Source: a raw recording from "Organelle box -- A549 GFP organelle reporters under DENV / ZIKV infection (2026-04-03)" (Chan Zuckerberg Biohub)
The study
Live A549 human lung adenocarcinoma cells, each well carrying one GFP-tagged organelle marker, are filmed every 6 h on a spinning-disk confocal, either uninfected (two replicate wells) or infected with Dengue or Zika virus.

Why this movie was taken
It is one field of a systematic collection, not chosen for what it shows. For this marker there are 9 Zika fields (well D5), 9 Dengue fields (C5) and 14 uninfected fields (A5, B5). This field is from the Zika well. Left panel: GFP-tagged GOLGA2, a Golgi apparatus marker, as a maximum projection that may not span the cells' whole depth, with gamma 0.7 and fixed contrast; the brightest parts can saturate. Right panel: label-free phase of the same field, one plane. 0.352 µm per pixel. Only 4 frames, at 0, 6, 12 and 18 h after the first; filming began a few hours after virus was added, exact time and dose not given. No channel shows which cells are infected. Cells may move, divide or detach unseen between frames; bleaching, drift and focus are not corrected. Fields of one well may overlap and are not independent replicates.

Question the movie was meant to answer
Do the Golgi marker's distribution and brightness, and the cells' shape and number, change over 18 h in the Zika-infected well, and how does this compare with uninfected and Dengue wells?

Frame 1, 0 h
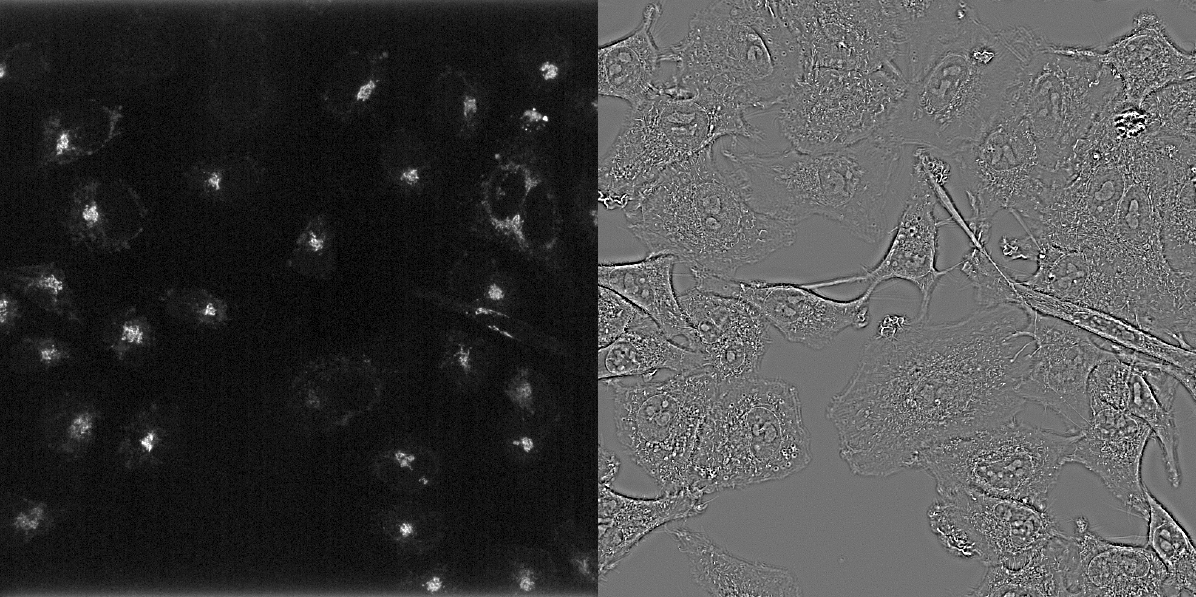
These are A549 lung epithelial cells reporting their Golgi through GFP-tagged GOLGA2 (GM130), a matrix protein on the cis face, where cargo arrives from the ER. GM130 helps tether incoming vesicles and supports the linking of stacks into a ribbon, which dynein normally gathers along microtubules near the centrosome. Zika depends on this pathway: in other work, flaviviruses replicate on remodelled ER, bud into its lumen, and mature in the Golgi, where furin cleaves prM. The experiment asks whether infection loosens or disperses this organelle, and whether cells shrink, round up or die.

For now most Golgi look intact. In most labelled cells GM130 forms one compact, convoluted cluster beside the nucleus, with a fainter pool around it that may be small vesicles, ER or unbound protein. A few cells differ: a large flat cell carries dim, scattered signal around its nucleus, one cell or pair has GM130 spread around two nuclear-sized voids, and a spindle-shaped cell has a stretched Golgi. Cell size, shape, cell-cycle history or tag level could explain these as well as infection, which is unmarked. Phase shows a well-spread, subconfluent layer with a few rounded, granular bodies, probably dying cells or remnants. Because virus was added hours earlier, this is not a pre-infection baseline.

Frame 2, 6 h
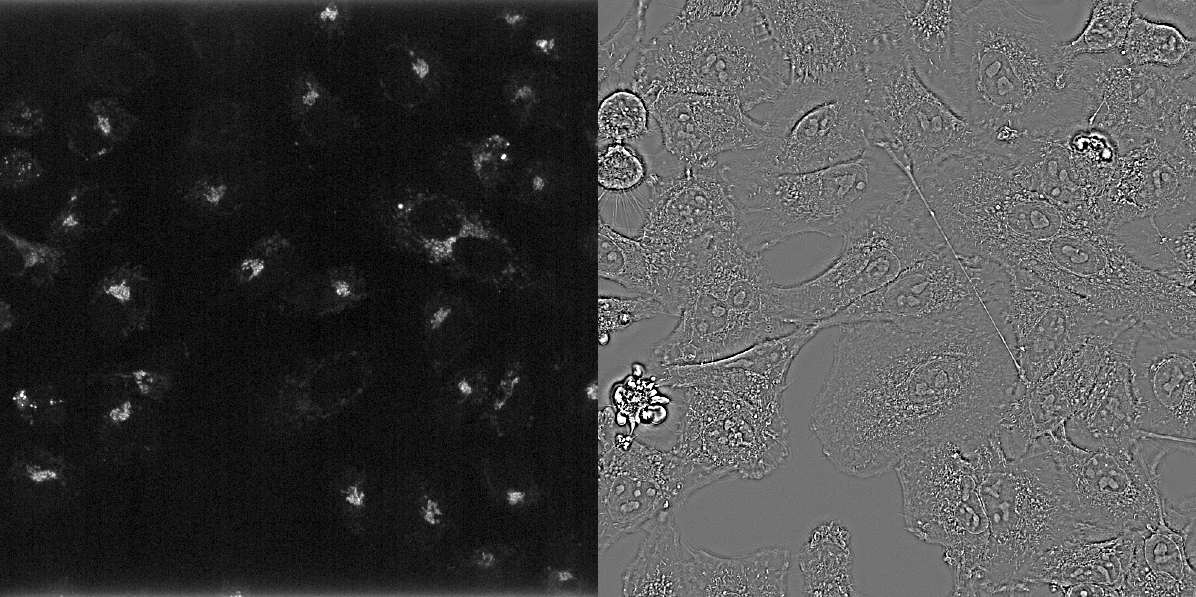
Over these 6 h most cells keep an assembled Golgi: GM130 still sits in one convoluted juxtanuclear cluster, so there is no layer-wide dispersal. The clearest changes are local. Two adjacent cells at the left edge have rounded up, the lower one with fine fibres still anchoring it, and their GM130 is now dim with scattered puncta. This fits mitosis or a just-divided pair: in other work, CDK1 phosphorylates GM130, blocking vesicle tethering, and the ribbon breaks up before rebuilding in the daughters. Infection-driven rounding is possible but less likely.

Lower on that side, a shrunken, heavily blebbed cell overlies bright, separate GM130 blobs, probably Golgi fragments in an apoptotic cell, where caspases cleave golgins. One death cannot be assigned to Zika.

The large flat cell stays spread with dim, scattered GM130, and the spread-out Golgi around two nuclear-sized voids persists, so both look like stable states rather than progressive fragmentation. Neighbouring cells have moved and flattened, partly filling gaps, which suggests that the layer remains largely healthy.

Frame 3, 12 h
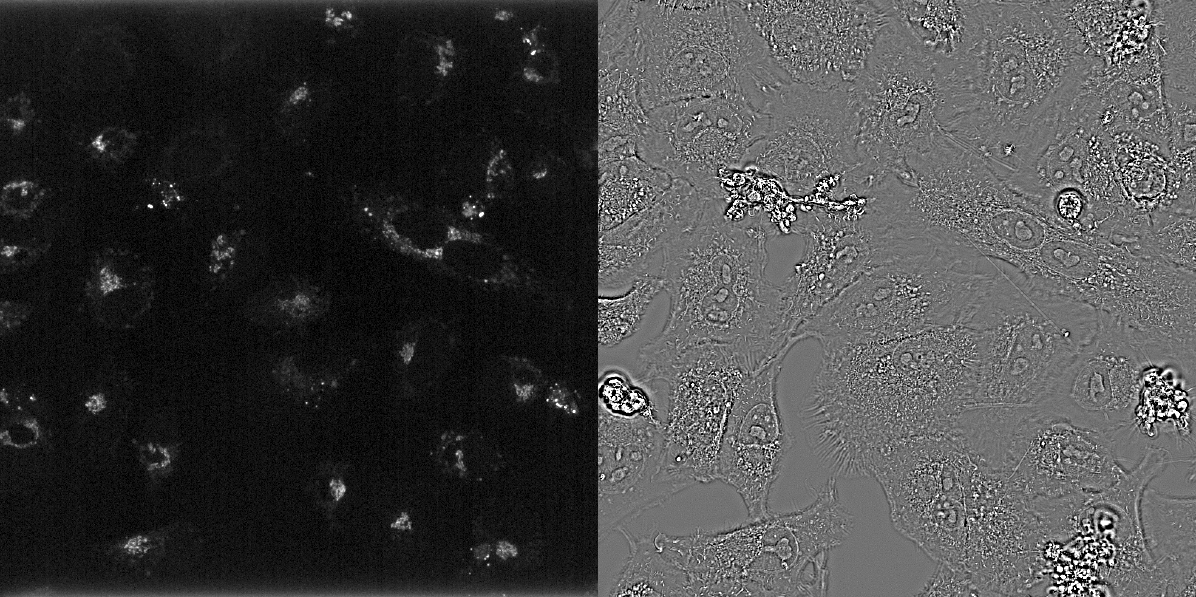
Cell death is now the clearest change, while most surviving cells still keep a Golgi beside the nucleus. Several cells have collapsed into granular, blebbed bodies, and dense refractile bodies cover about 6% of the field, up from 2.6% at 6 h; in three uninfected fields they stay near 1%, so this exceeds ordinary turnover there. The bodies in the upper middle and at the right edge coincide with bright, separate GM130 puncta, as expected if apoptotic caspases cut golgins and the ribbon breaks up. The upper-middle one lies where a cell with a compact Golgi stood at 6 h. Spreading infection could explain the losses, but infection is unmarked.

The living cells' Golgi have also loosened. GM130 forms open arcs, separate clumps or a dimmer patch, and half of a Golgi's signal now lies within a median 3.3 µm of its centre, against 2.3 µm at 6 h; the uninfected fields stay at 2.2–2.4 µm. In other work, Zika-infected astrocytoma cells disperse their Golgi around the viral replication compartment (PMC8699624). Early death, cell-cycle change or movement remain alternatives for single cells.

The rounded left-edge pair is gone, and spread cells with perinuclear GM130 occupy that area, which supports mitotic exit without proving it. The large flat cell shows fine fibres along a retracting edge and a few new bright puncta, so it is less static than I suggested. The GM130 around two nuclei persists.

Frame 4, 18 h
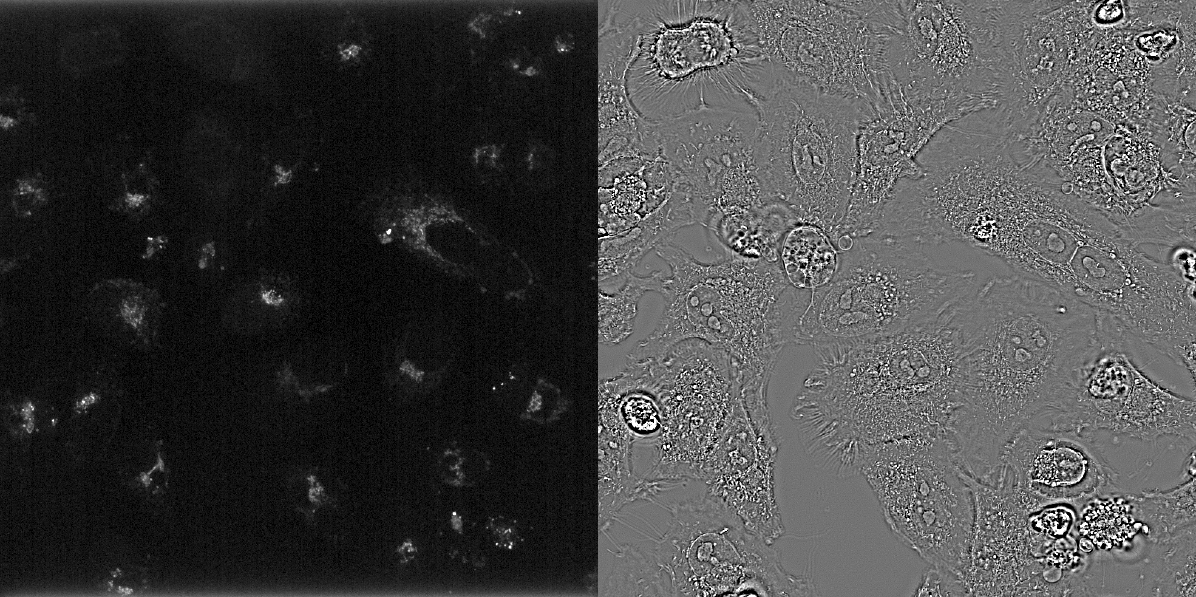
Cell rounding and death continue, while the remaining Golgi stay dimmer and somewhat looser than at 0 h without complete dispersal. Near the upper-middle remnant, a vesicle-filled round cell now holds dim, clumped GM130. It may be the spread neighbour with a broken-up Golgi at 12 h, which would suggest fragmentation before collapse. At lower right, a cell whose GM130 was already an open, scattered arc at 12 h has now probably rounded up beside a cluster of granular bodies, a second case in that order. At the upper left, another cell has retracted onto long fibres. Its GM130 is barely visible, but the cell in that place was just as faint at 6 and 12 h, so weak tagging explains the dimness, and only the rounding is new: mitosis or early detachment.

Some loosening reverses: the central cell's loose patch is now a compact, bright cluster, and the median Golgi tightens from 3.3 to 2.7 µm. Recovery is incomplete, because the median local GM130 brightness is about half its 0 h value, whereas three uninfected fields lost at most 17%. Single-cell remodelling therefore sits on top of a field-wide change that normal ribbon dynamics do not explain. The large flat cell has lost its puncta and keeps a dim perinuclear crescent.

In the binucleate-looking cell, GM130 has left the space between the nuclei and shifted toward one of them, beside a granular body with bright signal, possibly engulfed debris. Zika may contribute to the deaths, but no channel shows which cells are infected.

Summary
GM130 (GOLGA2), on the cis face of the Golgi, helps tether vesicles arriving from the ER and supports ribbon linking; microtubules and dynein normally hold the ribbon near the centrosome. In other work, Zika virions pass through this organelle to mature. At 0 h, already hours after virus addition, most labelled cells had one compact Golgi beside the nucleus. At 6 h this held, while two cells had rounded up, probably in mitosis, and one blebbed cell lay over separate GM130 blobs. By 12 h more cells had collapsed into granular remnants, some with bright GM130 puncta, and the Golgi of many living cells had become looser or arc-shaped. At 18 h rounding and death continued; the central cell's Golgi had become compact again, but the typical Golgi remained dimmer and somewhat looser than at 0 h. Surviving cells stayed largely spread and kept a perinuclear Golgi. Infection status was unmarked.

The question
Partly answered. GM130 loosened without complete dispersal: the median radius holding half of a Golgi's signal was 2.3 µm at 0 and 6 h, 3.3 µm at 12 h and 2.7 µm at 18 h. Its median local brightness fell by about half. Three uninfected fields held 2.0–2.4 µm and lost at most 17% of brightness, so bleaching common to all wells is unlikely to explain the fall. Loss of GM130 protein is not shown, because spreading also lowers local brightness and summed signal per Golgi fell 33% here against 1–25% there. Shape changed through edge retraction, rounding and collapse; dense refractile bodies rose from 1% to nearly 7% of the field, against about 1% or less in the uninfected fields. By eye, labelled Golgi in attached cells fell from about 29 to about 20, whereas uninfected fields kept or gained Golgi and nearly closed their gaps. A second Zika field and one Dengue field also gained refractile bodies (to 8% and 5%), and the Dengue field's Golgi loosened and dimmed similarly, so nothing here looks specific to Zika. One well per virus, few fields, unseen movement and unmarked infection prevent attribution to the virus in any cell.

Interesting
1. The Golgi may break up before a cell rounds. Near the upper-middle remnant, a spread cell with clumped GM130 at 12 h may be the vesicle-filled round cell at 18 h, and a lower-right cell with a scattered arc at 12 h appears rounded at 18 h. This could be virus-induced, as in infected astrocytoma cells whose Golgi disperses around the replication compartment (PMC8699624), or early apoptotic. Confidence is low to moderate because identity is uncertain; test with 10-minute imaging, a caspase reporter and viral envelope staining.

2. A large cell appears binucleate, with GM130 extended around both nuclei, then concentrated toward one side at 18 h. An uninfected field has a similar cell, so the arrangement itself needs no virus. Failed cytokinesis or cell fusion could create it, with centrosome position setting the Golgi. Confidence is moderate for two nuclei in one cell, low for the cause; test with membrane and centrosome markers and longer tracking.

3. Round granular bodies sit in or on spread cells, notably at the right at 12 and 18 h. They could be engulfed neighbours, or cells filling with the ER-derived vacuoles reported in Zika infection (PMC9555206). Confidence is low from one phase plane; test with z-stacks, membrane and lysosome dyes, and viral staining, against uninfected wells.

